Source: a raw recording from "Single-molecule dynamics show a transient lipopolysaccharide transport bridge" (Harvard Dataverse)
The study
The authors follow single dye-labelled subunits (LptA, B, C, D or E) of the machine that carries lipopolysaccharide from the inner to the outer membrane, in bacteria inferred to be live Escherichia coli.

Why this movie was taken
It is one of many recordings in an arabinose series (dose labels 0, 1, 5, 15, 30; concentrations unknown) inducing LptC(G153R), a mutant with disrupted binding to LptA. This one is dose 30; '43min' in the file name is unexplained. Yellow to white is labelled LptC, the inner-membrane-anchored subunit (tag and dye unknown), in TIRF, which lights only the cell side next to the coverslip. Blue is cell bodies from one inverted phase-contrast still taken about 40 s earlier and repeated in every frame, so it cannot show change and may be offset. Single panel, 150 frames 0.10 s apart, 0 to 15.2 s, the start of a 51 s recording; no stimulus during filming. The 30.7 µm square is a spot-rich crop at 0.080 µm per pixel, lightly smoothed, background subtracted, fixed contrast, without bleach or drift correction. Spots can vanish by bleaching, blinking or leaving the lit zone; some may be dye on the glass. Brightness and spot counts are not comparable between movies.

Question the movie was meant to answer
How do labelled LptC molecules move in cells induced to make LptC(G153R)?

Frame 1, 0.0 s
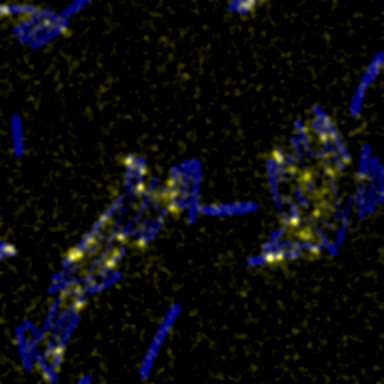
These bacteria, probably *E. coli*, build their outer membrane with lipopolysaccharide (LPS) made at the inner membrane. Earlier work shows that the ATP-driven LptB2FG complex extracts LPS and passes it through LptC, which is held in the inner membrane by a single helix, to LptA. LptA spans the periplasm to LptD/E, which inserts LPS into the outer surface. Outer-membrane proteins barely move, so LptC held in a complete bridge should be nearly stationary, while LptC without LptA should wander through the fluid inner membrane. G153R weakens the LptC–LptA contact, and the movie tests how labelled LptC moves once the mutant is induced. Whether the dye is on the mutant or on another LptC copy is not stated.

At the start, LptC is spread along the cell bodies of the two large clusters as compact spots over fainter haze, with no single preferred site. The brightest patches probably contain several molecules, and the haze could be fast-moving or out-of-focus LptC. Several isolated rods carry almost no signal, perhaps because of uneven labelling, expression or contact with the glass. Spots just outside cell outlines may reflect the offset cell image or dye on the glass. One frame cannot separate bridged from free LptC; persistence and displacement must do that.

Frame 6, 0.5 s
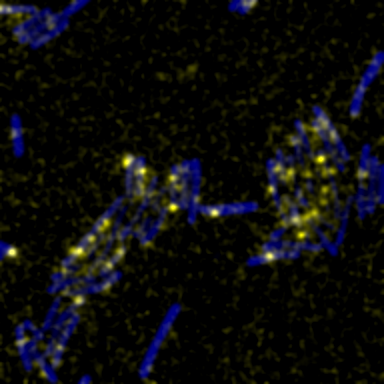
LptC already shows two behaviours within half a second: some molecules stay put while others come and go between 0.1 s frames. A spot at the outer tip of a cell at the top of the left cluster persists throughout, and the bright patch in that cluster's lower half remains but dims. Both could be LptC held in bridges, LptC slowed some other way, or, for the tip spot, dye on the glass. Elsewhere the pattern reshuffles, as expected for LptC diffusing in the inner membrane, though blinking and crowding prevent reliable linking of these spots.

The rod beside the left cluster corrects the earlier impression of nearly unlabelled cells: LptC appears there at 0.1 s, brightens by 0.3–0.4 s, and stays within about 0.3 µm. It probably entered the lit membrane, slowed from a blur, or came out of a dark dye state. So short a track cannot separate binding to LptA from slow diffusion.

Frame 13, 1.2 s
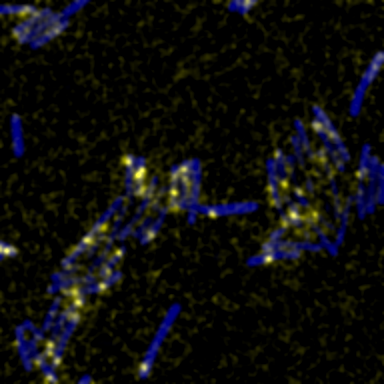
LptC continues to behave in two ways. The steadiest signal is in the rod at the lower edge of the right cluster, where a spot stays within about 0.2 µm of one site in every frame, although its brightness varies. This is what LptC in a bridge would look like, but confinement or dye on the glass would too. Within that cluster, two of the brightest 0.5 s spots are lost within a few frames, which fits mobile LptC but also blinking.

The tip spot in the left cluster is not continuous: it fades by 0.7–0.8 s and is back at the same site by 0.9–1.0 s. Blinking of a nearly immobile molecule is the simplest reading. LptC in the neighbouring rod behaves differently. It dims by half or more from 0.6 to 1.0 s without vanishing, while it lies about 0.3 µm to one side of where it started. Movement round the curved flank of the cell, toward the limit of the lit zone, probably explains part of that dimming.

In the isolated lower rod, LptC is compact near one pole from 0.8 to 1.2 s, where it had already flashed at 0.2–0.3 s. Return of one molecule, a relit dye or a new arrival would all fit.

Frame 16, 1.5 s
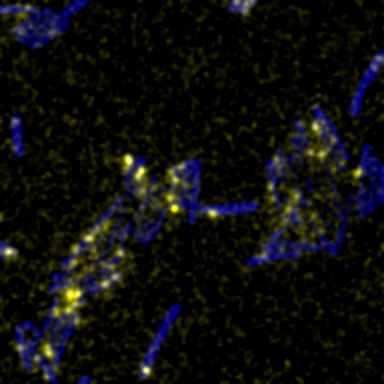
LptC keeps exchanging between compact, slow states and a mobile or dark pool, and one apparently fixed molecule is now lost. The spot in the rod at the lower edge of the right cluster, the steadiest at 1.2 s, is still bright at 1.3 s, weakens at 1.4 s and leaves only faint signal at 1.5 s. Release from LptA into the inner membrane would look like this, but so would bleaching or blinking, and no departing track is visible.

In the rod beside the left cluster, LptC dims to about half at 1.3–1.4 s but stays visible. It is then at its farthest from the rod's midline, about 0.4 µm to one side, and it brightens by 1.5 s as it starts back. LptC diffusing round the cell's curved surface, partly out of the lit zone, fits this better than a fixed dye switching off and on.

In the isolated lower rod, LptC stays near the pole within about 0.3 µm, now for half a second, so it is slow but perhaps only confined by the pole. The left cluster's lower patch brightens and broadens, probably from several overlapping molecules rather than a growing assembly.

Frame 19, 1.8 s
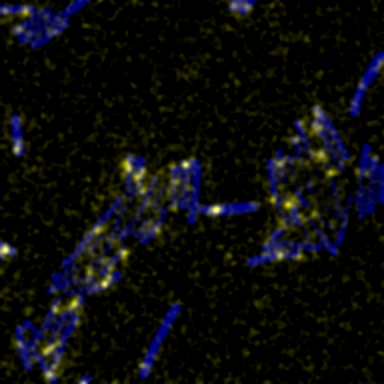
LptC keeps switching between slow and mobile or dark states, and the left cluster's largest concentration now breaks up. Its lower patch, brightest at 1.5 s, splits into several foci at 1.6 s and is a weaker, elongated band with a separate spot nearby by 1.7–1.8 s. This supports temporary overlap of several molecules over a stable assembly, though some of the loss could be bleaching or blinking.

LptC in the rod beside that cluster moves about 0.4 µm between 1.5 and 1.8 s, back to the midline and along the rod, and brightens as it does. That is slow diffusion in the inner membrane rather than a fixed site. The polar LptC in the isolated lower rod dims sharply at 1.8 s; no departing track shows that it was released.

At the right cluster's lower edge, the focus bright at 1.7–1.8 s lies about 1.2 µm along the edge from the one lost at 1.5 s. It was already faint there while the first still shone, so these are different LptC molecules, and the first has not come back. None of these short dwells proves LptA binding.

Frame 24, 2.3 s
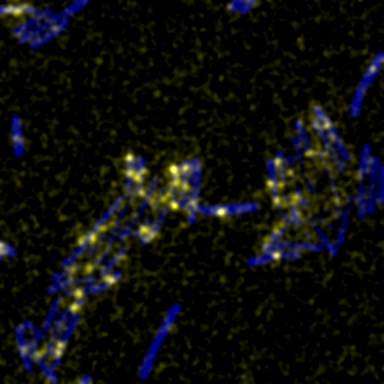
LptC now shows slow movement and near-arrest side by side. In the rod beside the left cluster, LptC moves about 0.4–0.5 µm along the cell toward its middle between 1.8 and 2.1 s, then stays there, staying visible while its brightness flickers. Slow diffusion in the inner membrane fits this path best, although more than one LptC molecule could contribute.

The left cluster gives a clearer candidate for held LptC. At the lower corner of the block of cells touching that rod, a focus that is faint at 1.8 s becomes bright at 2.0–2.2 s and stays within about 0.1 µm. Its site had been lit since before 0.5 s and was bright at 1.4–1.5 s. Flicker of an LptC that was already there is therefore a simpler reading than fresh capture by LptA. A second focus in the lower half holds similarly. LptA binding, other confinement or dye on the glass could hold either.

Elsewhere, foci along the cluster's upper edge rearrange lengthwise, the right cluster's brightest focus disappears, and the isolated lower rod loses its polar LptC, so dwells remain short.

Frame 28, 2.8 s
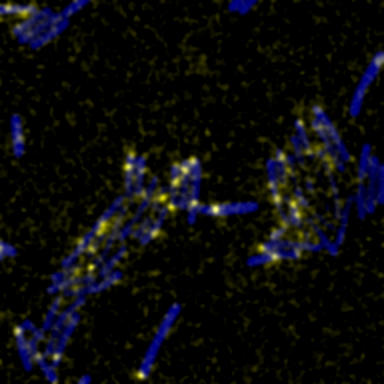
LptC in the rod beside the left cluster reverses course, drifting about 0.4 µm back toward the cluster between 2.3 and 2.8 s. It stays visible in each frame, so its arrest at 2.3 s was only a pause. An out-and-back path with uneven steps suits slow diffusion in the inner membrane better than a lasting bridge, which should hold LptC nearly still.

The two held candidates in the left cluster part ways. The focus at the lower corner of the cells touching the rod dims by about half at 2.4 s, is bright again at 2.6 s and persists, but has wandered about 0.3 µm, loosening the case for arrest. The lower-half focus holds position to 2.6 s, fades at 2.7 s and is lost by 2.8 s, through release, bleaching or blinking.

At the right cluster's lower edge, LptC also drifts, by about 0.6 µm along the edge between 2.3 and 2.7 s, and then dims. A second focus appears about 1.1 µm further along at 2.8 s while the first is still lit, so it is another molecule. In the isolated lower rod, LptC appears at one pole at 2.6 s and brightens there.

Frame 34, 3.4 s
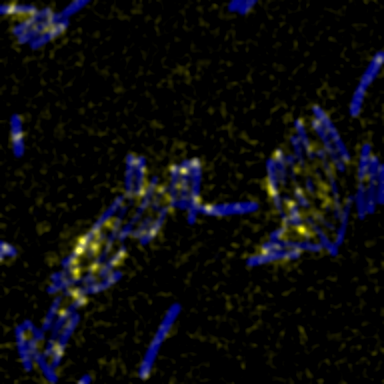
LptC now shows several longer dwells alongside one ambiguous loss. In the top-left cells, one focus has stayed within about 0.2 µm of a single site since about 1.9 s, the steadiest LptC candidate so far. Two neighbouring foci in the left cluster's lower half persist in every frame, each within about 0.3–0.4 µm. In the right cluster a focus just inside the lower-edge rods stays within about 0.2 µm from 3.1 to 3.4 s. Residual LptA binding by mutant or wild-type copies could hold LptC so still, as could other confinement or dye on the glass.

At the lower end of the left cluster's right-hand group, LptC is bright and nearly fixed from 2.9 to 3.1 s. It gives way at 3.2–3.3 s to two weaker foci, one about 0.5 µm away and one about 1 µm inward. A focus is back within about 0.4 µm of the first site at 3.4 s. Release into the inner membrane would fit, but so would dye flicker beside a second LptC.

LptC in the neighbouring rod dims and vanishes by 3.2 s; a focus about 0.5–0.7 µm nearer the cluster at 3.4 s fits either a mobile molecule or a new arrival. Polar LptC in the isolated lower rod flickers and shifts about 0.5 µm near the pole.

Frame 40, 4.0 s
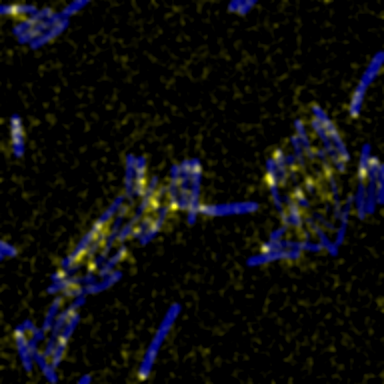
LptC again shows both modes. The focus in the top-left cells is still fixed, now for about two seconds. In the left cluster's lower half, another stays within about 0.3 µm in every frame from 3.4 to 4.0 s, though with more wander. LptC still bound to LptA, through a wild-type or residual mutant contact, could stay this put, but so could LptC confined some other way. Near the inner end of the neighbouring rod, another focus stays within about 0.2 µm from 3.6 s and brightens at 3.9 s. LptC within that rod creeps about 0.5 µm toward the cluster and dims, again suggesting slow diffusion.

The focus just inside the right cluster's lower-edge rods persists to about 3.6 s and is gone by 3.8 s, by release or dye loss. The left cluster's bright patch condenses at 3.7–3.8 s, then spreads into a band, which is probably transient overlap of mobile molecules. In the isolated lower rod, polar LptC fades and is bright again at the same pole by 3.8 s, which fits blinking or a new arrival.

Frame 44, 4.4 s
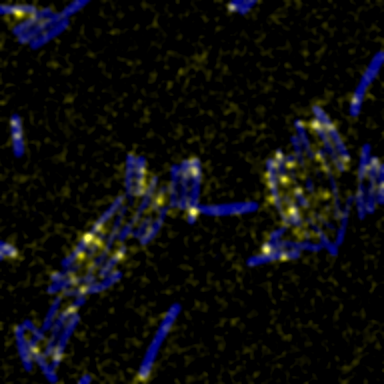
LptC holds still at several sites while turning over quickly at others. At the lower edge of the right cluster, one focus stays within about 0.2 µm in every frame despite flickering. In the top-left cells, one focus keeps its place within about 0.1 µm, and a second about 1 µm along the cell holds nearby while a third comes and goes. LptA-bound or otherwise confined LptC could explain these holds, and dye on the glass is possible.

At the inner end of the rod beside the left cluster, LptC is bright and fixed at 4.1–4.2 s. The signal then moves about 0.8 µm, to the base of the adjacent cells, by 4.3–4.4 s. A faint focus was already there, and LptC cannot cross between cells, so one dye fading while another brightens fits better than one jump.

In the left cluster's lower half, the long-lived focus seen at 4.0 s dims to about half in place by 4.3–4.4 s, so its weakening is not clear release. Along the right cluster's near side, the brightest focus gives way to weaker signal at 4.1 s, then separate foci at 4.3–4.4 s, probably different molecules slowing or lighting up.

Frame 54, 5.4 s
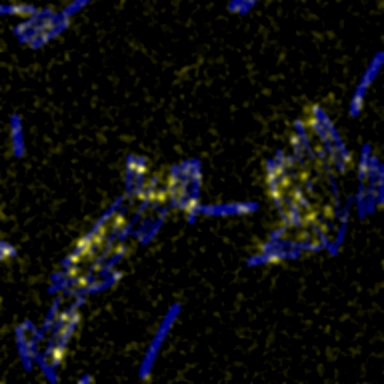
LptC now gives its clearest contrast between holding and gliding. In the lowest cells of the left cluster, a focus already faint at 4.4 s brightens by 4.6–5.1 s and stays within about 0.3 µm to 5.4 s. LptC held by a wild-type or residual mutant contact with LptA could sit this long, as could otherwise confined LptC or dye on the glass. At the base of the cells touching the horizontal rod, LptC also stays nearly put to 5.2 s, but the signal has shifted about 0.4 µm and dimmed by 5.4 s, loosening the case for a lasting bridge.

At the right cluster's lower edge, the focus that had held still dims sharply by 4.6 s. A different one, about 1.5 µm from it, shifts in small steps about 0.8 µm along the edge by 5.4 s. This second molecule is clearly not fixed, and its path favours slow membrane diffusion, since random steps can yield such a drift. The left cluster's brightest focus gives way to a string of weaker ones, probably separate, exchanging molecules.

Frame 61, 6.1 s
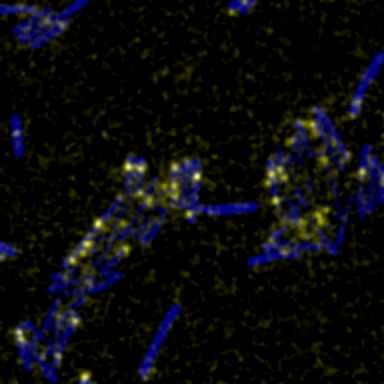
Several LptC molecules keep dwelling while others are lost, so slow states persist but individual ones end. At the top of the left cluster, two foci less than 1 µm apart appear in every frame, each staying within about 0.3 µm; one sits at the site occupied since about 2 s. A focus on the inner edge of the lower half does likewise until 6.0 s, then shifts slightly. LptA binding through wild-type or residual mutant contacts could hold them, but other confinement remains possible.

In the lowest cells, the held candidate at 5.4 s fades from 5.6 s to faint haze without an obvious departing track. Its gradual dimming suggests overlapping dyes or dye flicker as readily as release. The gliding LptC at the right cluster's lower edge reverses: it brightens at 5.7 s, moves about 0.7 µm back the way it came by 5.8 s, and dims to faint signal at 5.9 s. That return trip marks it as diffusing, not carried in one direction.

Mobile or blinking LptC also makes brief appearances: a focus beside the left cluster's inner cells lasts only from 5.6 to 5.7 s. The large patch condenses at 5.5 s, then resolves into separate foci along the outer cell by 6.0 s, again favouring transient overlap over stable assembly.

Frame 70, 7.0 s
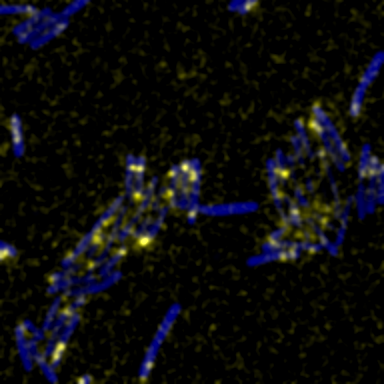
LptC dwells lengthen at several sites, and one rod now shows two molecules apart. In the isolated lower rod, LptC near the pole appears as two foci from 6.7 s, about 0.5 µm apart at first and over 1 µm apart by 6.9–7.0 s. Two LptC molecules must share this pole, so dwells there need not belong to one molecule.

The two foci in the cells at the top of the left cluster remain through the interval, each within about 0.3 µm, though they overlap at times; one site has been lit almost continuously since about 2 s. On the near side of the right cluster, another LptC focus stays bright and within about 0.4 µm from 6.3 to 7.0 s. Binding to LptA by wild-type or leftover mutant contact could hold LptC this way, as could other confinement or dye on the glass.

At the lower end of the left cluster's right-hand group, LptC is bright by 6.7 s and nearly still to 7.0 s, about 1 µm from the focus seen there at 3 s, so this is probably another molecule. In the small isolated rod, signal is smeared along much of its length at 7.0 s, consistent with diffusion during an exposure or several molecules. The right cluster's lower-edge signal remains weak.

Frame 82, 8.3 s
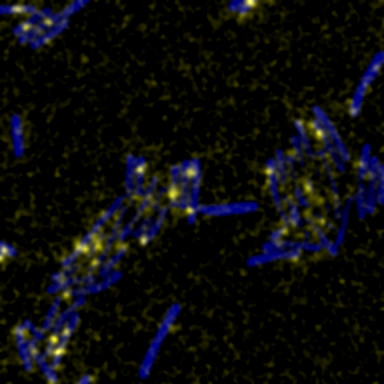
LptC dwells tightly at several sites. In the left cluster's lower half, a focus stays within about 0.2 µm of its site from 7.2 to 8.1 s before dimming and shifting by 8.3 s. Freely diffusing inner-membrane LptC would usually move further in nearly a second, so LptA binding through a wild-type or residual mutant contact is possible. The focus still jitters by about 0.1 µm, and other confinement or dye on the glass remains possible. A focus in the right-hand group's upper cells is steadier, fixed from 7.1 to 7.7 s; it fades at 7.9 s and is back by 8.1 s. At the lower end of that group, bright LptC weakens by 7.2 s and returns within about 0.4 µm by 7.9 s. Loss at such sites need not mean release: blinking or a second LptC explains it as well.

In the isolated lower rod, the two polar foci close to about 0.5 µm at 7.2 s. One is lost at the pole by 7.5 s, while the other glides inward, about 0.6 µm from 7.3 to 7.9 s, dimming as it goes. Slow diffusion away from the pole fits this well. Several foci emerge from haze along the left cluster's outer cells at 8.3 s.

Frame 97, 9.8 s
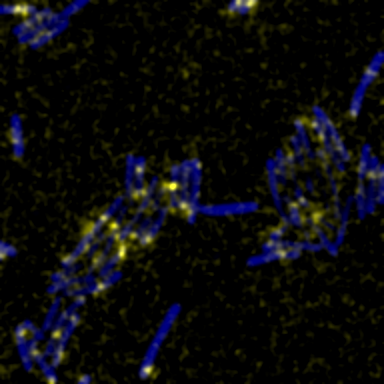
Several LptC molecules are held at once in the left cluster, each for most of a second or more. In its outer cells, a focus stays within about 0.2 µm from 8.4 to 9.4 s, then slides about 0.5 µm while dimming by 9.8 s, more like resumed diffusion than a simple dye switch-off. On the inner cells, one focus is fixed within about 0.1 µm from 9.0 to 9.8 s, one of the tightest holds in these cells. Another, more jittery, stretches about 0.4 µm along its cell by 9.8 s. Free LptC in the inner membrane would typically spread several times farther than the fixed one, so attachment to LptA through wild-type or residual mutant contacts is plausible, though other confinement or dye on the glass is not excluded.

LptC in the rod across the cluster's lower half instead creeps about 0.9 µm along it from 9.0 to 9.8 s, if it is one molecule. LptC bound to LptB2FG but not LptA could probably drift this way, though free LptC might too.

In the isolated lower rod, LptC reappears by 8.5–8.6 s about 1 µm from the pole, close to where the gliding focus had faded, and stays near there: a relit dye, a return to the lit side or a new arrival.

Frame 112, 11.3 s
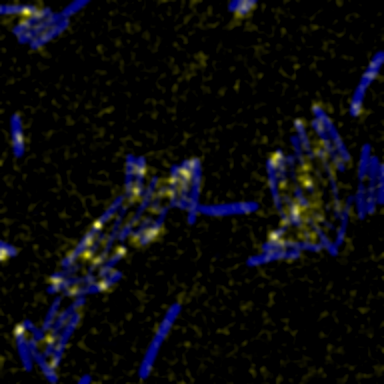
LptC pairs arrest with slow drift again. The right-hand focus in the top-left cells stays within about 0.2 µm from 10.1 to 11.3 s, at the site lit for most of the clip. It is the stillest LptC signal here, and could be a surviving bridge or dye on the glass. In the left cluster's right-hand group, the focus brightest at 9.8 s recurs within about 0.3 µm until 10.8 s, dimming at 10.0 s, and is weak by 11.3 s. In the neighbouring top cells, another LptC stays within about 0.3 µm from 10.3 to 11.3 s while fading. Binding to LptA through wild-type or residual mutant contacts could hold either, as could other confinement; the fading could be release, bleaching or blinking.

In the lowest cells, LptC stays put to about 10.3 s, then shifts roughly 0.8 µm by 10.8 s. If this is one molecule, it suggests a pause within diffusion, perhaps after losing a partner.

The creeping LptC in the rod across the lower half is lost by 10.6 s; a focus back there at 11.3 s may be another molecule. The isolated lower rod goes dark by 10.6 s, while foci light up inside the right cluster, as LptC slows, enters the lit membrane or leaves dark dye states.

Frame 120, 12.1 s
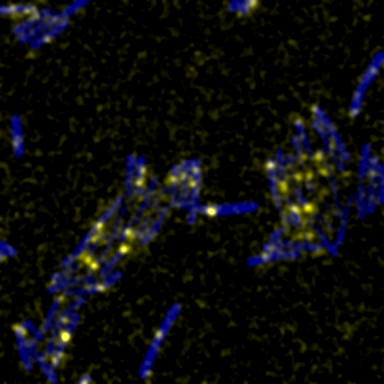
LptC is newly held at three sites while older holds end. In the rod beside the left cluster, dark until 11.6 s, LptC appears faintly near the inner end at 11.7 s, brightens by 12.0 s and stays within about 0.2 µm. In the lowest cells of that cluster, a focus strengthens at 11.7 s and is equally still to 12.1 s. Inside the right cluster, another stays within about 0.3 µm from 11.6 s despite dimming at 11.8 s. LptA binding through wild-type or residual mutant contacts could arrest them, but half a second also allows slow or confined diffusion, and each could simply be a dye lighting up.

At the lower end of the left cluster's right-hand group, bright LptC at 11.4 s fades to haze by 12.0 s. Stepwise release cannot be told from bleaching of overlapping molecules.

The isolated lower rod regains polar LptC at 11.8 s; a mid-cell focus at 12.1 s, about 3 µm away, is probably a different molecule.

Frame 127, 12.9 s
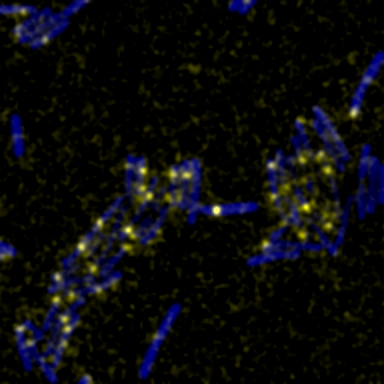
LptC is held tightly at one site in the left cluster and more loosely at others. On the inner cells of its lower half, a focus stays within about 0.1 µm of one place from 11.9 to 12.9 s, little more than the jitter of a fixed spot. LptC in the rod beside that cluster moves about 0.3 µm toward mid-cell by 12.2 s, then stays within about 0.2 µm to 12.9 s, dimming sharply at 12.8 s and recovering at the same site. That return favours dye flicker on a slow LptC over release and recapture. Wild-type or residual mutant binding to LptA could hold either, but this rod's earlier drifts show that such pauses may not last.

Near the inner end of the right cluster's lower-edge rods, LptC brightens at 12.2 s and stays within about 0.3 µm, weakening by 12.9 s. The focus inside that cluster holds to 12.4 s, blurs at 12.6–12.8 s and sharpens again in place, perhaps through overlapping molecules.

In the left cluster's lowest cells, the hold seen at 12.1 s ends by 12.3–12.4 s, and the isolated lower rod's mid-cell focus is lost by 12.3 s. Neither loss leaves a clear departing track, so bleaching or blinking remains as likely as release.

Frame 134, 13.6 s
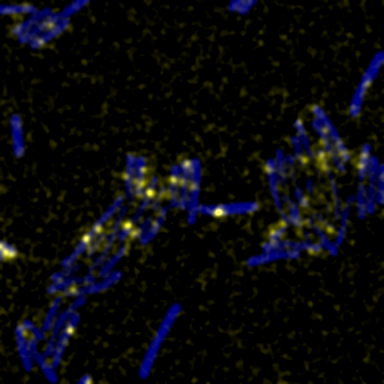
LptC in the rod beside the left cluster is slow but not fixed. It remains within about 0.2 µm of its mean position from 12.2 to 13.6 s, bright almost throughout, yet it inches both along the rod and toward one flank, covering about 0.4 µm in all. A complete bridge should be stiller. The right-hand focus in the top-left cells shows what near-arrest looks like: it keeps its place within about 0.2 µm throughout this interval, as it has since about 10 s. LptA binding through a wild-type or residual mutant contact could hold it, or it could be dye on the glass.

In the left cluster's outer cells, two LptC foci stay put to 13.1 s, then draw closer by 13.6 s; the lower one shifts about 0.7 µm if it is one molecule. Such pauses interrupted by drift fit slow membrane diffusion better than a lasting bridge, though a different molecule may have lit up. An inner focus below them is lost by 13.3 s, and the right cluster's central focus fades by 13.1–13.2 s, neither with a traceable departure.

In the cell cut by the left border, LptC signal brightens from 13.3 s and spreads over about 1 µm, probably several molecules.

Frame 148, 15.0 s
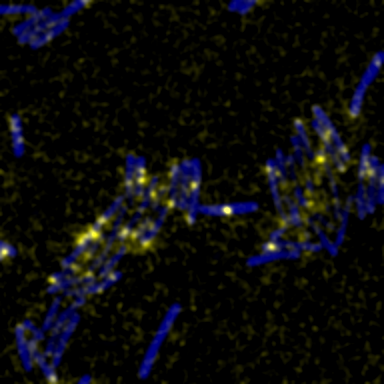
LptC in the rod beside the left cluster leaves its site by moving sideways. Between 13.4 and 13.9 s it shifts about 0.3 µm across the rod to one flank, dims sharply there at 13.9 s and is gone by 14.1 s. LptC diffusing round the curved membrane, out of the lit zone, fits this well, although bleaching at that moment is possible. A bright focus about 0.7–0.9 µm nearer mid-cell appears at 14.8–15.0 s, either the same LptC returning or a second one.

In the left cluster's outer cells, LptC stays at one site within about 0.4 µm to 14.8 s, but a neighbouring focus smears and merges with it, then the signal spreads into a band by 15.0 s. Overlapping slow and mobile molecules explain this better than one stable bridge.

The top-left focus is still fixed, and at the right cluster's lower edge LptC holds within about 0.2 µm from 14.3 s. Wild-type or residual mutant binding to LptA could hold either, as could other confinement or dye on the glass. The focus in the left cluster's lowest cells fades to haze by 14.5 s.

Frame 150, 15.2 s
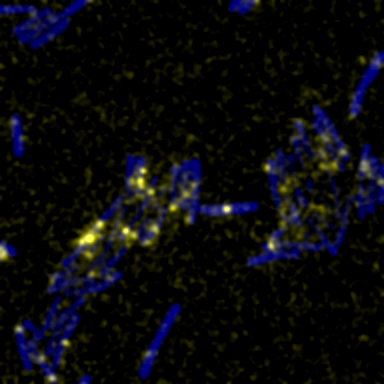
LptC ends the clip as it began, with some molecules held and others lost within 0.1 s. The focus in the top-left cells is still at the site it has kept since about 10 s. In the rod beside the left cluster, the focus that appeared at 14.8 s stays within about 0.1 µm, and the one at the right cluster's lower edge, in place since 14.3 s, also remains but weakens. By contrast, the focus at the left cluster's lower-left tip and the brightest one in the right cluster both collapse to weak signal at 15.2 s, through departure, blinking or bleaching. The outer-cell band condenses to one bright focus with a smaller neighbour, again fitting overlap of slow and mobile molecules.

Over 15 s, most LptC that could be followed wandered a few tenths of a micrometre within half a second, and many apparent holds drifted or jittered more than a fixed spot should. Only a few sites stayed truly still, one of them for at least 5 s. That suits LptC that is mostly mobile in the inner membrane, with a small fixed fraction perhaps still bound to LptA or stuck as dye on the glass. Whether G153R caused that balance needs comparison with uninduced cells.

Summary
In earlier work on these bacteria, the ATP-driven LptB2FG complex passes LPS through inner-membrane LptC to LptA, which spans the periplasm to LptD/E. A complete bridge should hold LptC nearly still; without LptA, LptC should diffuse in the inner membrane. G153R weakens the LptC–LptA contact.

Labelled LptC was both slow and mobile from the first half second, with no clear trend in behaviour over 15.2 s. In the rod beside the left cluster, LptC drifted 0.4–0.5 µm toward mid-cell (1.8–2.1 s) and back (2.3–2.8 s), and dimmed when it lay toward the rod's flank. A later focus there was slow from 12.2 to 13.8 s, then slid sideways and was lost. LptC at the right cluster's lower edge glided 0.8 µm (4.4–5.4 s) and returned (5.8 s). Truly still foci were few: one in the top-left cells kept its place from 10.1 to 15.2 s, at a site lit for nearly the whole clip, and two in the left cluster lasted about a second (8.9–10.2 and 11.9–12.9 s). Bright patches repeatedly resolved into separate foci, probably overlapping molecules rather than assemblies.

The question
In these cells LptC is mostly mobile, with a small fixed fraction. Molecules that could be followed moved a median of about 0.25 µm in 0.4 s, roughly 0.06 µm²/s; faster LptC is missed. Of tracks lasting at least 0.8 s, about 6% here and 5% in another dose-30 recording were as still as fixed spots. In two uninduced recordings and one at dose 1, the share was about 21–22%. Fewer held LptC molecules at high induction is what loss of LptA binding predicts. This movie alone cannot show it, and the comparison rests on five recordings. Dye on the glass, unequal crowding and bleaching, and not knowing which LptC carries the dye keep the cause open.

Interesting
1. One focus in the top-left cells outlasts all others and hardly moves. It could be a bridge that survives through a wild-type contact, or dye on the glass. Confidence that it is fixed is high; that it is a bridge, low. An LptA-depletion control and labelled cell-free coverslips would test it.

2. LptC in the rod beside the left cluster dims as it nears the flank (0.6–1.4 and 13.6–13.9 s), so some losses are probably movement round the cell, out of the TIRF zone, rather than blinking or release. Confidence is moderate, from one rod. Tracking with deeper illumination would test it.

3. LptC lingers or recurs near some cell ends: the isolated lower rod, where two foci separate at 6.7–7.0 s, and the leftmost tip of the lower cells, lit for most of 5.6–12.9 s. Polar confinement, favoured sites or several molecules could explain it. Confidence that signal recurs is moderate; that poles are special, low. Recurrence maps against randomized positions and fixed-cell blinking controls would test it.

